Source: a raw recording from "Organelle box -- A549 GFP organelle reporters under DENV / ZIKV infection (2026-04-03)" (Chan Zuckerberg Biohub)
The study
Live A549 human lung adenocarcinoma cells, each well carrying one of six GFP-tagged organelle markers, were imaged in 3D by spinning-disk confocal every 6 h in two uninfected wells, a Dengue-infected well and a Zika-infected well. The collection lets organelle appearance be compared across these conditions over time.

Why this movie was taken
It is one of 17 uninfected control fields (wells A3 and B3) for this marker, alongside 9 Dengue and 9 Zika fields. No virus was added here. Left panel: GFP-tagged PNPLA2, a lipid-droplet marker, shown as a maximum projection that may not span the whole cell depth, reduced in size, gamma 0.7, fixed contrast; the brightest parts can saturate. Right panel: label-free phase of the same field, one plane, reconstructed from brightfield. Scale 0.352 µm per pixel. Only 4 frames, at 0, 6, 12 and 18 h after the first; cells can move, divide or detach unseen between them. Bleaching, drift and focus are uncorrected. Fields of one well may overlap and are not independent replicates. The field was not chosen for any event.

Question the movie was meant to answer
Without virus, how do the PNPLA2-GFP signal and the cells' number, shape and position compare across 18 h, and does anything change?

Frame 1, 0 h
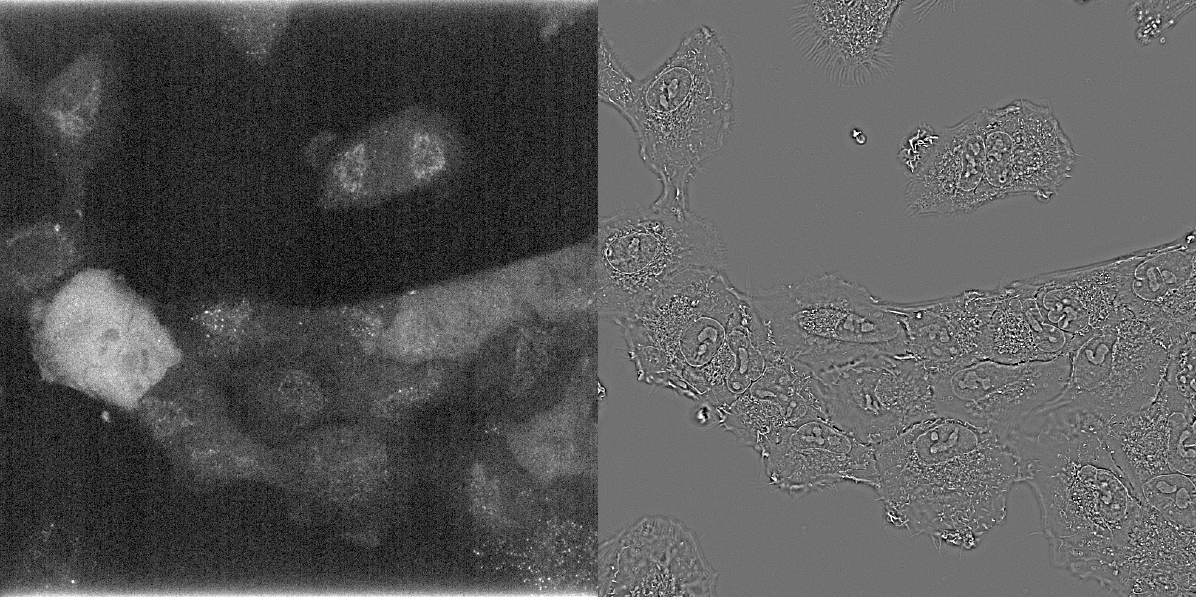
These are A549 lung adenocarcinoma cells, an epithelial line that stores fatty acids as triglyceride in lipid droplets. PNPLA2 (ATGL) is the lipase that starts breaking that store down. In other cells it moves between cytosol, ER and droplet surfaces, where its coactivator CGI-58 raises its activity, so punctate GFP suggests droplet-bound enzyme and diffuse GFP an unbound pool. GFP position alone does not measure lipolysis. Flaviviruses such as dengue can draw on these lipids; this uninfected field shows how much the marker and cells vary without virus.

The cells now form a subconfluent, cohesive band, with spread bodies, intact nuclei and prominent nucleoli in phase, and no obvious mitotic rounding. Free margins border open substrate, and a small separate island lies in the gap, probably two cells, each with marker gathered near a nucleus.

Marker level is graded between neighbours. One region, possibly two adjoining cells or one binucleate cell, is filled with diffuse PNPLA2-GFP, nuclei apparently included, sparing only small nucleolus-like patches. It probably expresses more reporter than droplets can bind. At the other end of the band, several cells hold a diffuse, intermediate level. The dimmest cells carry clustered puncta, consistent with droplets, though phase granules alone cannot confirm that.

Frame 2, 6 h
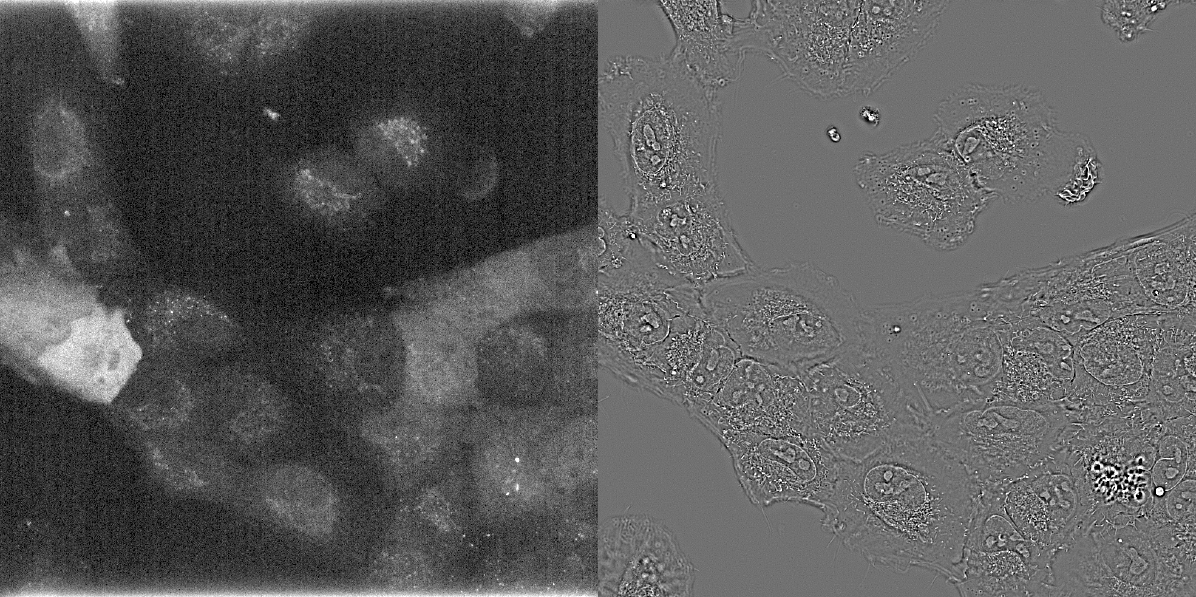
The sheet stays attached and cohesive while its cells rearrange and spread, as expected of subconfluent A549 with open substrate to crawl into; cells cover roughly 72% of the field, up from about 60%. The diffuse PNPLA2-GFP region has shifted and now splits along a sharp edge into a very bright cell and a dimmer neighbour, with a nucleus on each side. That favours two adjoining cells over the single binucleate cell I allowed earlier, with different reporter levels or cell thickness. Beside them, probably the same dimmer cell now spreads its puncta in an arc around the nucleus rather than a tight cluster; droplet transport or cell flattening could do this without any change in lipolysis.

The island pair is pulling apart: its nuclei, about 10 µm apart before, are now about 19 µm apart, though the cells still share a border of some 25 µm and each keeps its own puncta cluster. Above, spread cells replace the spiky-edged one, probably by spreading and migrating in. One cell in the sheet, itself diffusely labelled, carries coarse refractile vesicles with a few bright GFP spots among them: enlarged droplets, vacuoles or overlying dying material are all possible. No mitosis is visible, though one could fall between frames.

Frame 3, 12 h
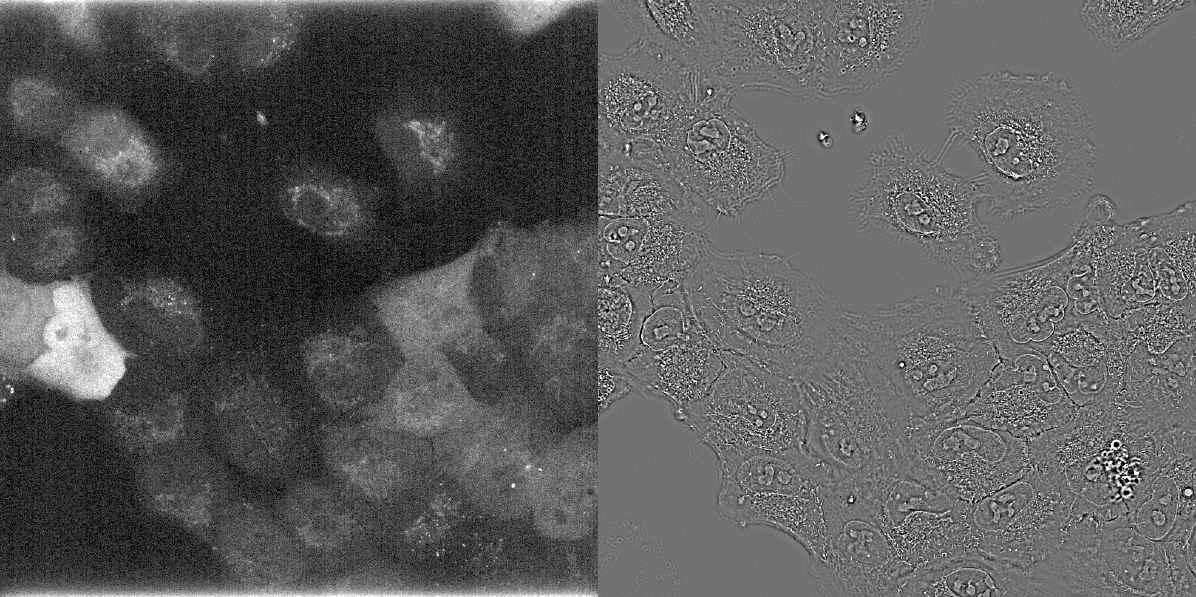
The sheet keeps rearranging while staying attached, and the reporter differences between cells persist. The very bright cell has reshaped but still meets its dimmer neighbour at a sharp edge, which strengthens the two-cell reading. Its nucleus now stands out as slightly brighter than the cytoplasm, with darker nucleolus-like patches, consistent with unbound PNPLA2-GFP entering the nucleus. A second strongly diffuse cell body now enters at the upper-right margin, where only a dim cell tip lay before, so inward migration probably adds to the bright population.

The island cells, their nuclei now about 39 µm apart, remain linked by thin strands and a narrow contact, probably adhesions stretched as they pull apart. One has redistributed its marker around its nucleus, while the other keeps a compact, mesh-like cluster; droplets and ER are hard to separate here.

Several cells now occupy the left margin where fewer lay before, one bulging into the gap. Migration or an unseen division could explain this. The separate cell below the sheet is gone, leaving faint residue, so it crawled away or detached. The cell with refractile vesicles remains, its vesicles partly overlapping an intact nucleus and still containing bright GFP spots, but their identity is unresolved. No mitotic figure is visible.

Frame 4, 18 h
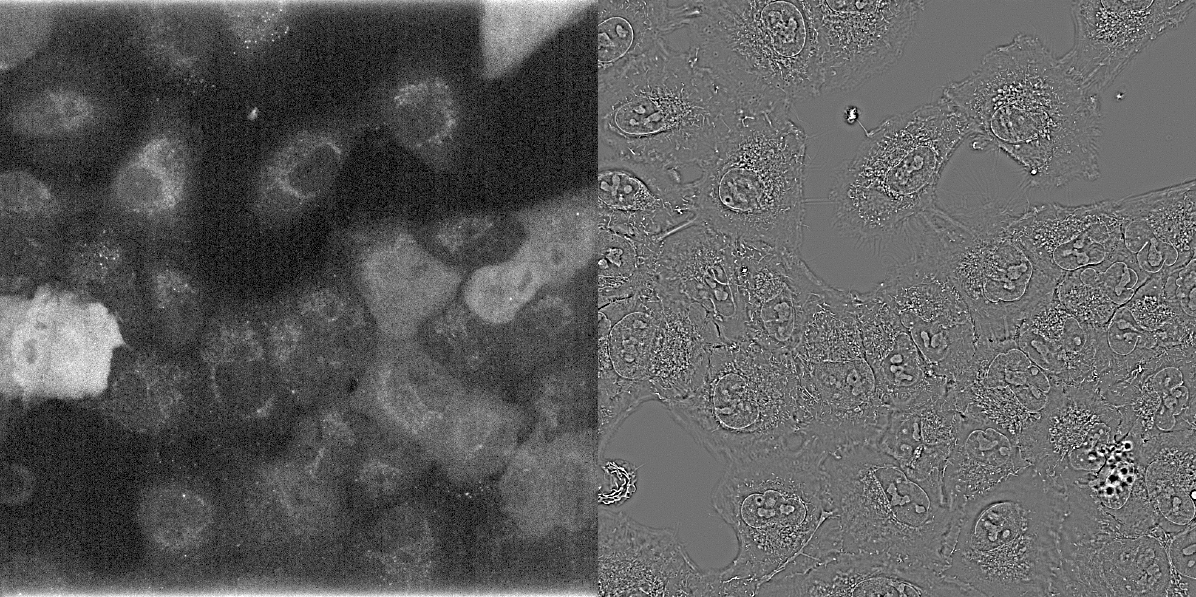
The sheet is becoming more crowded and closing its gap, as expected of adherent A549 cells that migrate and probably proliferate; cells now cover about 90% of the field, from about 80% at 12 h. Several closely packed nuclei occupy its upper part, where fewer, broader cells lay at 12 h. Unseen divisions, inward migration or both could explain this. The island cells have re-broadened their contact at adjoining corners, yet their nuclei stay about 42 µm apart, so they adhere without drawing back together. Strands now link them to the sheet, and one touches the bright upper-right cell.

The island cell with the compact mesh now has PNPLA2-GFP arching around its nucleus. This suggests droplets or ER repositioning, not necessarily altered lipolysis. The bright upper-right cell has advanced, and another diffuse, bright cell now wedges in at the right margin; migration is likely, though increased expression is possible. The very bright cell still fills its nucleus, while its dimmer neighbour is reduced to a strip at the field edge.

The refractile vesicles persist but now straddle a border between two cells, and their bright GFP spots are gone or faint. A division sharing them out, or overlying debris, could explain this. A rounded, ruffled body at the lower-left edge could be a dying cell or a protrusion of one outside the field. Most cells remain spread, so reporter heterogeneity and rearrangement need no virus.

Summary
PNPLA2 (ATGL) starts triglyceride breakdown at lipid-droplet surfaces, and A549 cells crawl, spread and adhere as an epithelial sheet. At 0 h the sheet is a cohesive band beside open substrate. Dim cells carry clustered marker near their nuclei, several others hold a diffuse intermediate level, and a very bright region holds diffuse reporter even in its nuclei. By 6 h the sheet has rearranged, the island pair is separating, and one sheet cell carries coarse refractile vesicles. At 12 h strands and a narrow contact still join the island cells, more cells occupy the left side of the gap, and a second very bright cell enters at the margin. By 18 h the sheet is denser, the island contact has broadened although the nuclei stay about 42 µm apart, and marker curves around both. The very bright region contains two nuclei at 0 h and a brightness step between them at 6 and 12 h; at 18 h the dimmer partner is only a strip at the field edge. Two cells are therefore likely. These changes fit migration, probable proliferation and organelle repositioning; lipolysis itself was not measured.

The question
Partly answered. Without virus, PNPLA2-GFP remains very uneven between cells in all four frames, and diffuse and clustered patterns both persist. Typical signal over cell-covered area is nearly flat, so no overall rise or loss is evident. Within that continuity, some cells redistribute marker around the nucleus, most clearly the island pair. Cell cover rises steadily, from about 60% to 72, 80 and 90% of the field, and recognisable nuclei from about 21 to 27, 33 and 38, some entering from outside. Three other uninfected fields also fill in. Most cells stay attached, although one separate cell has gone by 12 h and a rounded, ruffled body at 18 h may be a dying cell. No division is seen here, but another field of the same well shows a cell dividing at 12 h. Six-hour gaps and the field edge prevent separating division from migration. Uncorrected bleaching, focus and projection depth prevent a firm intensity trend, and a few fields cannot establish the control range.

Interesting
1. The brightest cells contain diffuse PNPLA2-GFP that reaches the nucleus. Reporter may exceed droplet binding capacity, or cleaved GFP may be spreading freely. The pattern is clear, the cause uncertain. Blotting sorted bright and dim cells for free GFP, then adding oleate with a neutral-lipid dye, would separate these.

2. The island's nuclei lie side by side at 0 h, about 10 µm apart, with marker clusters on their outer sides; they separate to about 40 µm by 12 h, and the clusters become arcs around the nuclei by 18 h. The cells could be recent sisters whose droplets or ER reposition as they spread. Redistribution is fairly certain; sister origin is a guess. Frequent imaging with droplet, ER and nuclear markers would test this, and nocodazole would test microtubule dependence.

3. Coarse refractile vesicles, not evident at that place in the sheet at 0 h, persist from 6 to 18 h. Bright GFP spots lie among them at 6 and 12 h but not at 18 h, when the vesicles straddle a border between two cells. They could be large droplets, vacuoles or engulfed or overlying debris. Persistence is fairly certain, identity unknown. Neutral-lipid, lysosomal and membrane dyes in 3D could distinguish them.

